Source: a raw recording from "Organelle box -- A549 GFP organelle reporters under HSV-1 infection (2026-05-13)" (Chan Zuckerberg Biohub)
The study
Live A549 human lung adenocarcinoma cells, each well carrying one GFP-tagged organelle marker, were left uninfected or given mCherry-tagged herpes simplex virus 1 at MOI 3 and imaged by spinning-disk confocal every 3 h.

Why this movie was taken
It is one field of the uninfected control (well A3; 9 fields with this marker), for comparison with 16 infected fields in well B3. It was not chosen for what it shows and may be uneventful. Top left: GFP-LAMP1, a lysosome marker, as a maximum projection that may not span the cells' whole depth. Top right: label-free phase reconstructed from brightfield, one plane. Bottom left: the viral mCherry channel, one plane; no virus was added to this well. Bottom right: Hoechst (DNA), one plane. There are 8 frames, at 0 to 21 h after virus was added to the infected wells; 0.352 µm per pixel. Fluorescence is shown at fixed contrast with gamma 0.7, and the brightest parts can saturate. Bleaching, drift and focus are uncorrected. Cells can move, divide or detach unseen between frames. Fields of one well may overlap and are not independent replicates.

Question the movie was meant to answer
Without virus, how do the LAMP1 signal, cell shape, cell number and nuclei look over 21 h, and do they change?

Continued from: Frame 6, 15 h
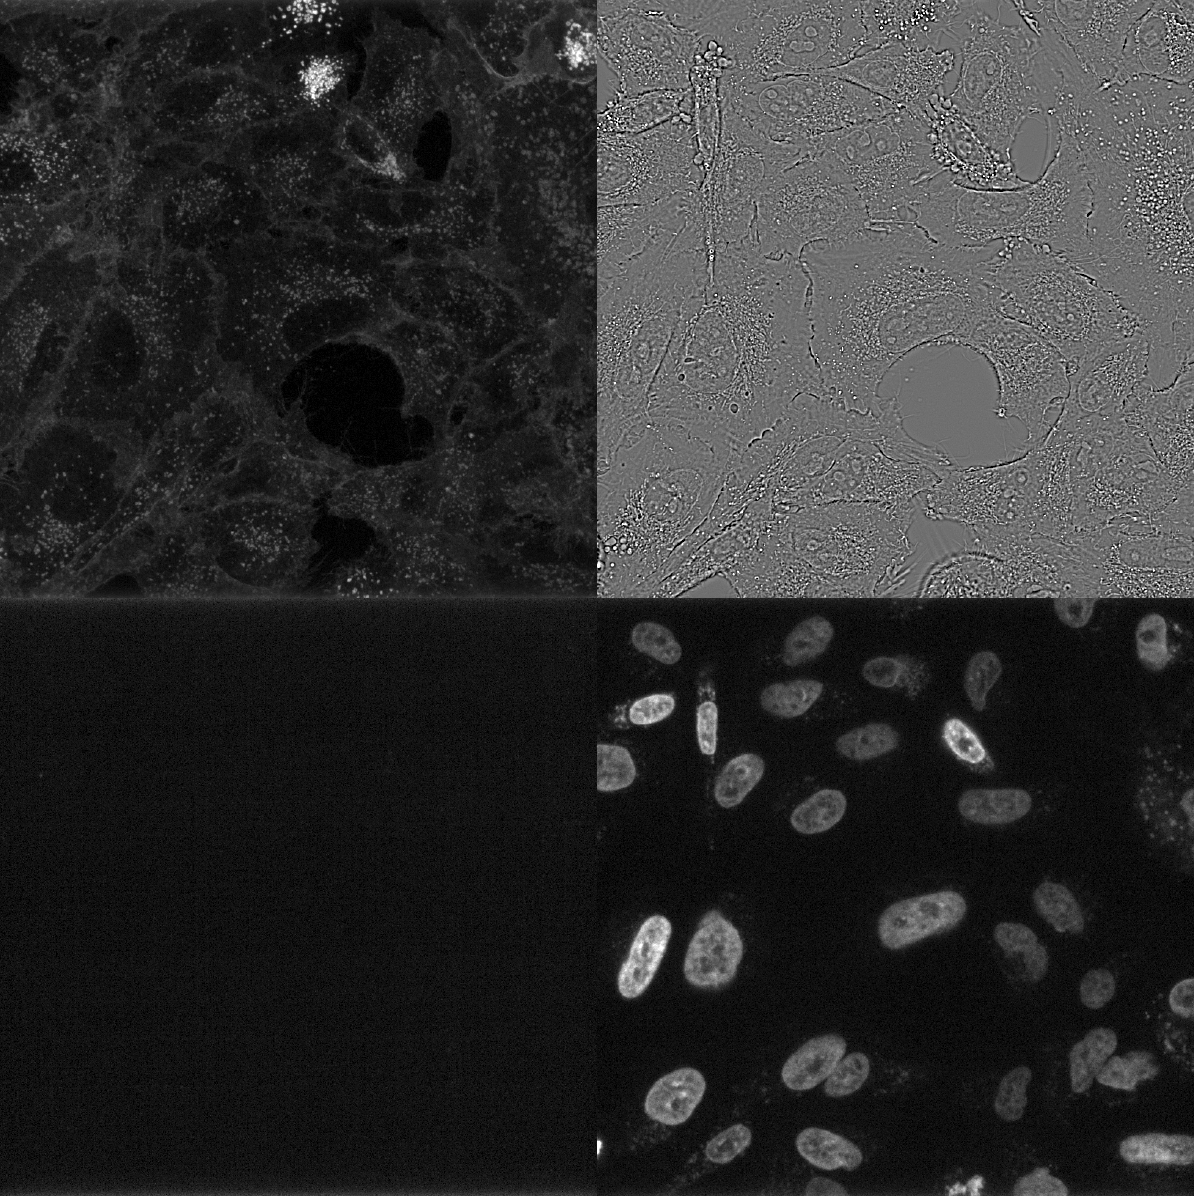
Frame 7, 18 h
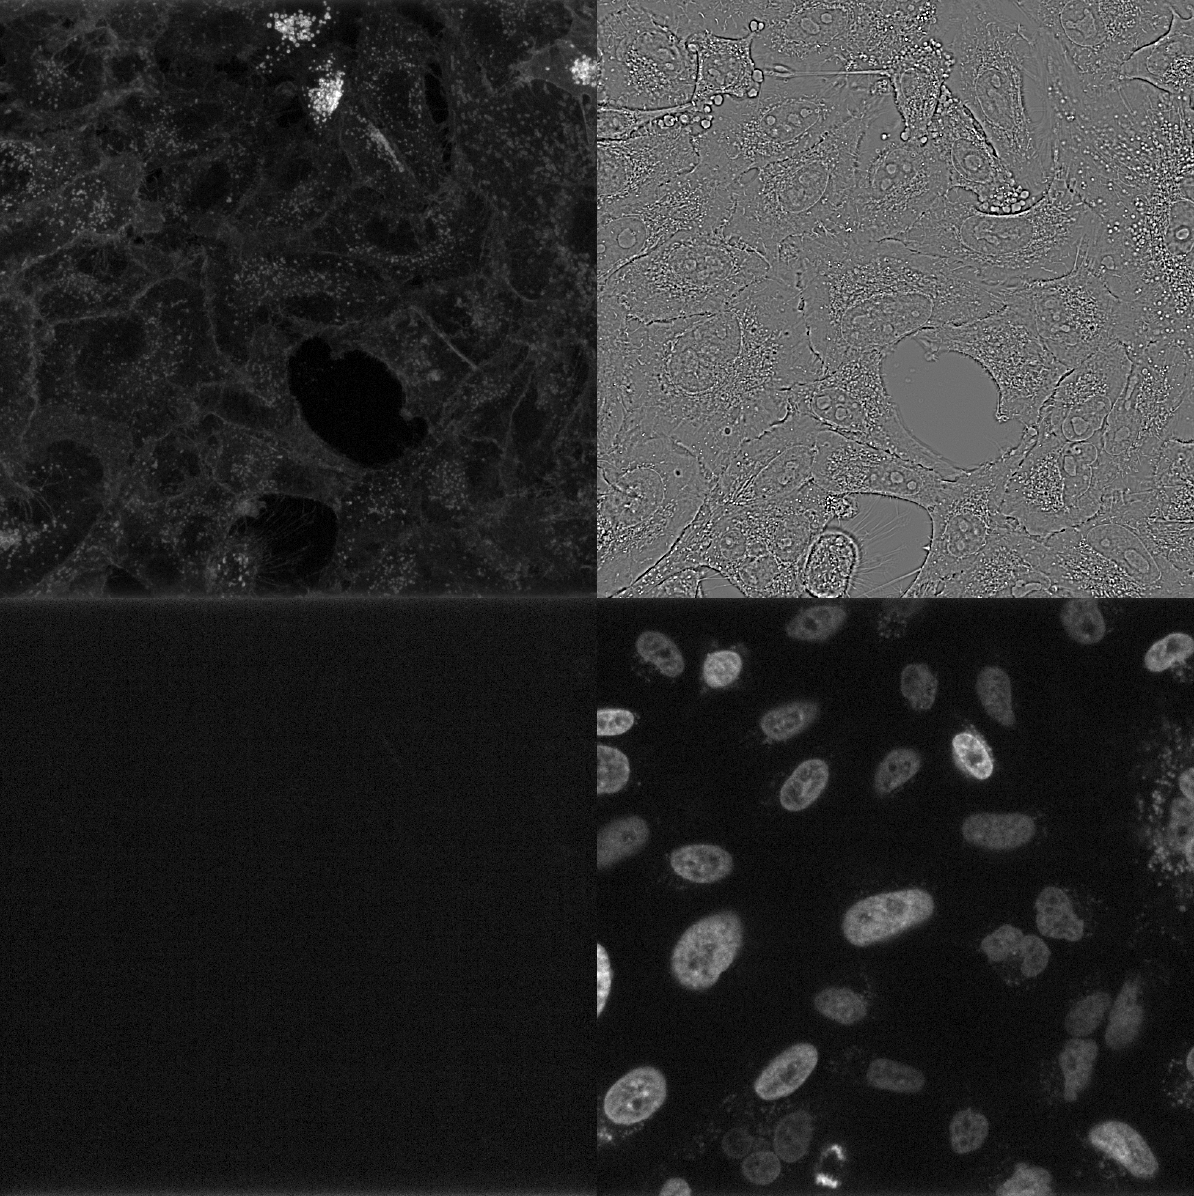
An A549 cell at the lower edge is dividing. The flat cell whose intact nucleus lay there at 15 h is now a compact body on straight retraction fibres, which LAMP1 also outlines across the gap. Its condensed DNA forms two bright masses roughly 10 µm apart, joined by faint arcs, so a prometaphase ring cut by one plane is at least as likely as anaphase. The 15 h rounded cell's clumped DNA is gone and spread cells occupy that area, consistent with mitotic exit, but I cannot link daughters to it. Nearby, three dim, round nuclear bodies appear together, perhaps one multinucleate cell or recent daughters.

The multi-part cell's presumed daughters keep lobed or paired nuclei. The round gap beside them persists but loses its fine threads.

The long-tailed bright-nucleus cell probably shortens, its nucleus rounding, while another flattens with blebs at one end. The lysosome-packed cell narrows beside a long thin process, yet its cluster stays compact. In a second packed cell at the upper edge, LAMP1 compartments now show as rings nearly 2 µm across, so these lysosomes have probably swollen. A large flat cell at the field's edge carries many phase-bright granules and big, dim LAMP1 compartments, where Hoechst specks overlap LAMP1. Elsewhere LAMP1 remains punctate, and nuclei number slightly more, partly through arrivals.

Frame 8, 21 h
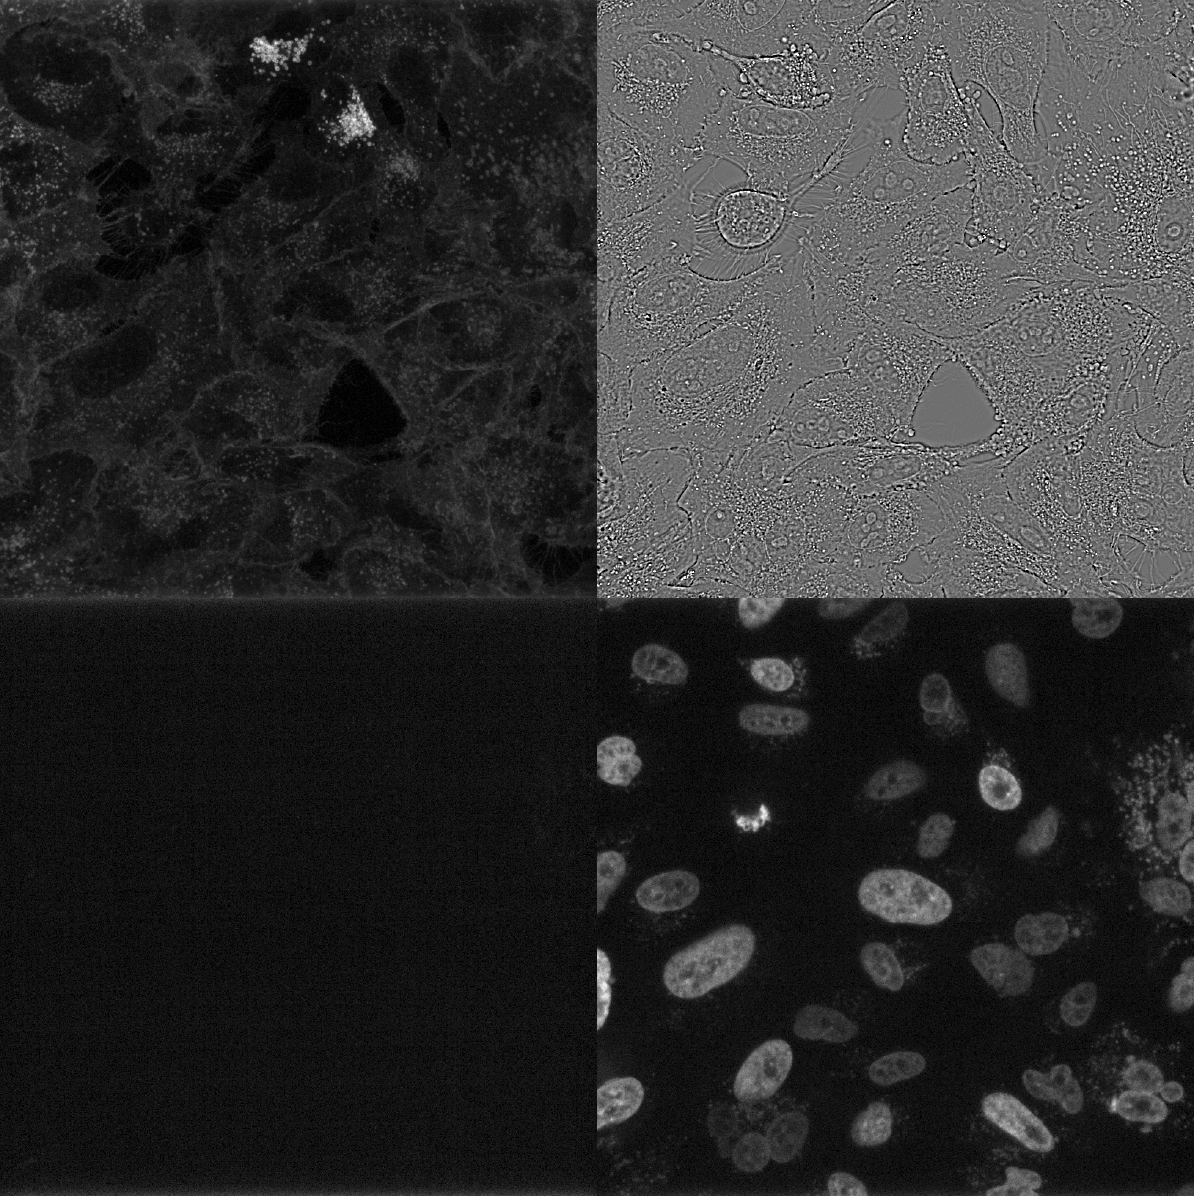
Another A549 cell enters mitosis, in the upper left interior of the sheet. The flat cell with an oval nucleus there has probably become the rounded cell about 22 µm away. It stands on radiating retraction fibres, and its condensed chromatin forms an open arc, fitting a prometaphase ring cut by one plane. Its retraction opens gaps crossed by LAMP1-outlined threads.

The lower-edge mitotic figure is gone. Spread cells occupy its place and gap, and two compact nuclei nearby share the mother's unusually strong Hoechst, so they are probably its daughters. The three dim bodies remain grouped, favouring one multinucleate cell over recent daughters. The large gap narrows to a triangle. The binucleate cell with the satellite nucleus has probably migrated back into view, its nuclei still ringed by Hoechst specks.

The two lysosome-packed cells keep bright clusters while moving. One bright-nucleus cell trails a long process.

Over 21 h without virus, nuclei rise from about 22 to nearly 40 cells' worth, through division and arrivals. Shapes change constantly. LAMP1 stays mainly punctate, but typical puncta are about a third as bright as at 0 h, while their number hardly changes and diffuse LAMP1 has held since 6 h. No death is confirmed.

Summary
These A549 cells form a living, proliferating sheet in which migration, adhesion and division continually redraw the gaps while lysosomes are kept and shared out. From 0 to 6 h, crawling and spreading cut the open area from about 20% to 5%. At 9 h two cells round up on retraction fibres with condensed DNA. By 12 h pairs of flat cells occupy their places, with small nuclei whose summed Hoechst nearly equals each mother's. Between 12 and 15 h the stationary cell with the multi-part nucleus is replaced by probable daughters beside a new round gap; its division was not seen. A lower-edge mitosis appears at 18 h, in prometaphase or anaphase, with probable daughters at 21 h, when another interior cell is in mitosis.

Most cells keep LAMP1 compartments as dispersed puncta, including through mitosis, while a few pack them beside the nucleus. Bright-nucleus cells alternate between blebbed, spread and tailed forms. The blebbed cell at 0 h was therefore probably not dying, although its identity was inferred across 3 h gaps.

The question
Partly. LAMP1 keeps its mainly punctate layout and about the same number of puncta, but typical puncta dim steadily to about a third of their 0 h brightness, while diffuse LAMP1 falls by about a quarter by 6 h and then holds. Puncta also dim by about half or more in three other uninfected fields of this well, and in one infected field, so dimming alone is not a sign of virus or of lysosome loss. Bleaching, focus, and dilution by growth and division could contribute. Cells move and change shape constantly, yet most stay attached and flat, with mitotic rounding and reversible blebbing. There are about 22 cells' worth of nuclei at 0 h, 24 at 6 h, 30 at 12 h and nearly 40 at 21 h, partly from arrivals. Nuclei vary from the start, and no death is confirmed. One field cannot give normal rates.

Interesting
1. A few cells pack LAMP1 into perinuclear clusters that hold their brightness to 21 h while puncta elsewhere fade, which uniform bleaching alone would not explain. In one, compartments become rings nearly 2 µm across by 18 h, suggesting swelling. Lysosome expansion, stress or high tagged-protein expression are possible. The pattern is clear, its cause unknown. Test with endogenous LAMP1 staining, an acidity probe and an autophagic-flux assay.

2. The multi-part nucleus may have given rise to three cells (12–15 h), which would suit multipolar mitosis with extra centrosomes. Confidence is low: two of the nuclei already account for the mother's Hoechst, and the third may be a neighbour. Image tubulin, centrosomes and histone every few minutes.

3. Two presumed persistent cells, one in the left interior and one central, have nuclei that grow from about 365 µm² at 6 h to over 500 µm² at 21 h (roughly 35 µm long), without visible division. Their summed Hoechst in one plane rises by about half while most nuclei dim, suggesting DNA replication. This could be G2 delay or polyploidy, with flattening or focus as alternatives. Hoechst dyes can damage DNA, and a related dye causes G2 arrest in other cells (PMC5962532). Confidence is moderate for size, low for cause. Use a FUCCI reporter, DNA-content measurement and a no-Hoechst, low-light control.

